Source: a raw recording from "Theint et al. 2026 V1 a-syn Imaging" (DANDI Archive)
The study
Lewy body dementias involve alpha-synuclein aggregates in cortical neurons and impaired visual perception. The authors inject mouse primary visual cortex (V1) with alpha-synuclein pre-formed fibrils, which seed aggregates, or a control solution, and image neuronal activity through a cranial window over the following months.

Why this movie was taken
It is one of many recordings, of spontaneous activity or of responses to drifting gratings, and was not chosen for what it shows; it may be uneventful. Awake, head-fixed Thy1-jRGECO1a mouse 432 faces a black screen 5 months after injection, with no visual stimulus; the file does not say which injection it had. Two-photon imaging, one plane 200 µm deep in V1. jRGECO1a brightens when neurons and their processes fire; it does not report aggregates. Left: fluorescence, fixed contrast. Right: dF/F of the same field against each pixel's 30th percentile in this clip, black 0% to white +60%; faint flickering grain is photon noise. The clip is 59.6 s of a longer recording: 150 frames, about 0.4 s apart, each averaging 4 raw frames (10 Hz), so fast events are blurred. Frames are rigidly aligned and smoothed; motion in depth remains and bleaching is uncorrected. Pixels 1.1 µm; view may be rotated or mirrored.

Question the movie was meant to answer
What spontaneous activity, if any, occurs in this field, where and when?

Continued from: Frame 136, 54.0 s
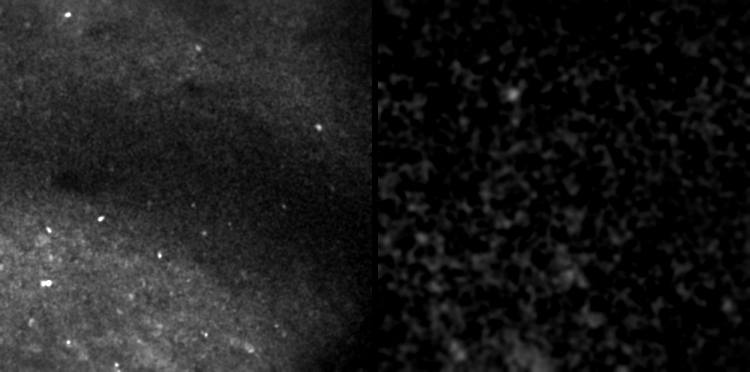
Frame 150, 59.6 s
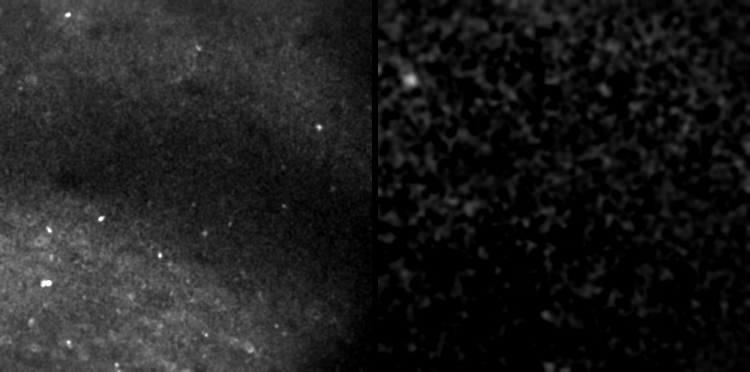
The network ends the clip in sparse firing, with no sustained shared event. At 54.4 s the neuropil falls 7–8% below its typical level. At 54.8 s it stays as low in the lower field while the upper field begins to recover. One upper-right soma then reaches about 55%, and a weaker ring appears below it beside the dark band. That ring lies to the right of the neuron that has fired repeatedly at the band's upper edge and is not the same cell. Three lower-edge sites rise too, among them the second cell of the 53.2 s pair and the lower-left-edge soma seen earlier. These scattered rises against a low background are more like weak independent firing than a group burst.

At 55.6 s the repeatedly active lower soma fires again, at about 45%. By 56.0 s neuropil has returned to a few percent above typical with few active somata, and it fades through 56.8 s. At 58.4 s another trough, 8–12% below typical, crosses the whole field, and at 59.2 s the neuropil rebounds as the right-hand upper-field cell from 31.6–32.0 s and 40.8–41.2 s reaches about 80%.

At 59.6 s one upper-left neuron rises to about 45% over a pale body as the lower neuropil drops; the same site has been up several times before. Overall, the clip shows mostly intermittent single-cell firing by cells that return again and again, with a few brief group events.

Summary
In layer 2/3 of V1, firing opens calcium channels, jRGECO1a binds the incoming calcium and brightens, and clearance dims it within a frame or two. Without a visual stimulus, recurrent, thalamic and arousal-related inputs could drive this firing. Here strong events typically peaked about 65% above baseline, fell to roughly 40% of the peak in the next 0.4 s frame and to under 20% in the one after. That fits the fast signal of Thy1-jRGECO1a mice, whose half-decay after visual responses is 0.11–0.18 s [PMC6181368], so one-frame disappearance is expected of a real burst.

Firing was sparse and brief, and the same cells kept returning. One neuron at the upper edge of the dark band fired at 0.0, 2.4, 6.8, 8.4, 43.2–43.6 and 46.8–47.2 s, with weaker events between. A lower soma fired at 3.2, 11.6, 27.6, 37.6–38.0, 52.4 and 55.6 s. Other strong single-cell events were an upper-left cell at 10.4 s, an upper-right cell at 16.8 s and another at 38.8 and 40.4 s, a lower-edge cell at 16.8–18.4 s, another lower-edge cell at 21.2 s, a lower-neuropil cell at 27.2–27.6 s, an upper-field cell at 40.4–40.8 s, and a lower-left-edge cell at 28.4 and 53.2 s. Groups of lower cells lit together at 3.2, 11.6 and 38.0 s. Diffuse neuropil signal swung by up to about 12% either way, with brief troughs at 20.8, 30.0, 49.6–50.0, 54.4 and 58.4 s.

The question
The movie answers most of it. Spontaneous activity occurs as brief, intermittent signals in single neurons scattered through the upper field and lower neuropil, usually one to three at a time. About 40 soma-sized sites were active at least once, roughly three-quarters of them more than once, though the weakest crossings may be noise. The best candidate for co-activation is 3.2 s, when seven sites were active together, more than independent timing readily gives (chance about 1%); four of them were up together again at 11.6 s. No event was sustained beyond about a second. Vessel shadows changed no more than noise, and bright and dim frames show the same structure, so movement in depth is not needed to explain most events. It cannot be excluded, and it is most likely at 23.6 and 45.6 s, when fixed structure matched worst. Activity beneath the dark band is poorly sampled. Spike rates, the effect of injection and any link to aggregates cannot be determined.

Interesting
1. A small set of cells fires repeatedly, and part of the lower group lights together at 3.2, 11.6 and 38.0 s. This could be a recurring ensemble; in other awake mice, layer 2/3 visual cortex forms ensembles in spontaneous activity that can persist for weeks [PMC8376248]. It could instead be preferred common input, or cells that happen to lie in focus. Confidence is high for single-cell recurrence, moderate for the group, low for cause. Test with longer volumetric imaging and a calcium-insensitive reference fluorophore.

2. Field-wide swings appear even in the dark band and fade within about a second. They are faster than blood volume usually changes, and most measurable bright puncta do not follow them in proportion, which argues against laser or detector drift. Diffuse neuropil calcium, including out-of-focus signal, is the likeliest source; small depth movements remain possible. Other recordings in this dataset swing as much or more. Confidence is high that the swings occur, moderate for neuropil calcium. Test with a reference fluorophore, fast z-stacks, and pupil and locomotion tracking.

3. Bright puncta persist through the clip, largely independent of nearby firing. They could be sensor-filled lysosomes, which jRGECO1a forms and which stain for LAMP-1 [PMC4846379], or lipofuscin; this movie gives no reason to call them aggregates. Confidence is high in persistence, moderate for lysosomes. Test with emission spectra, unlabelled littermates, and LAMP1 and phospho-synuclein staining of the same tissue.

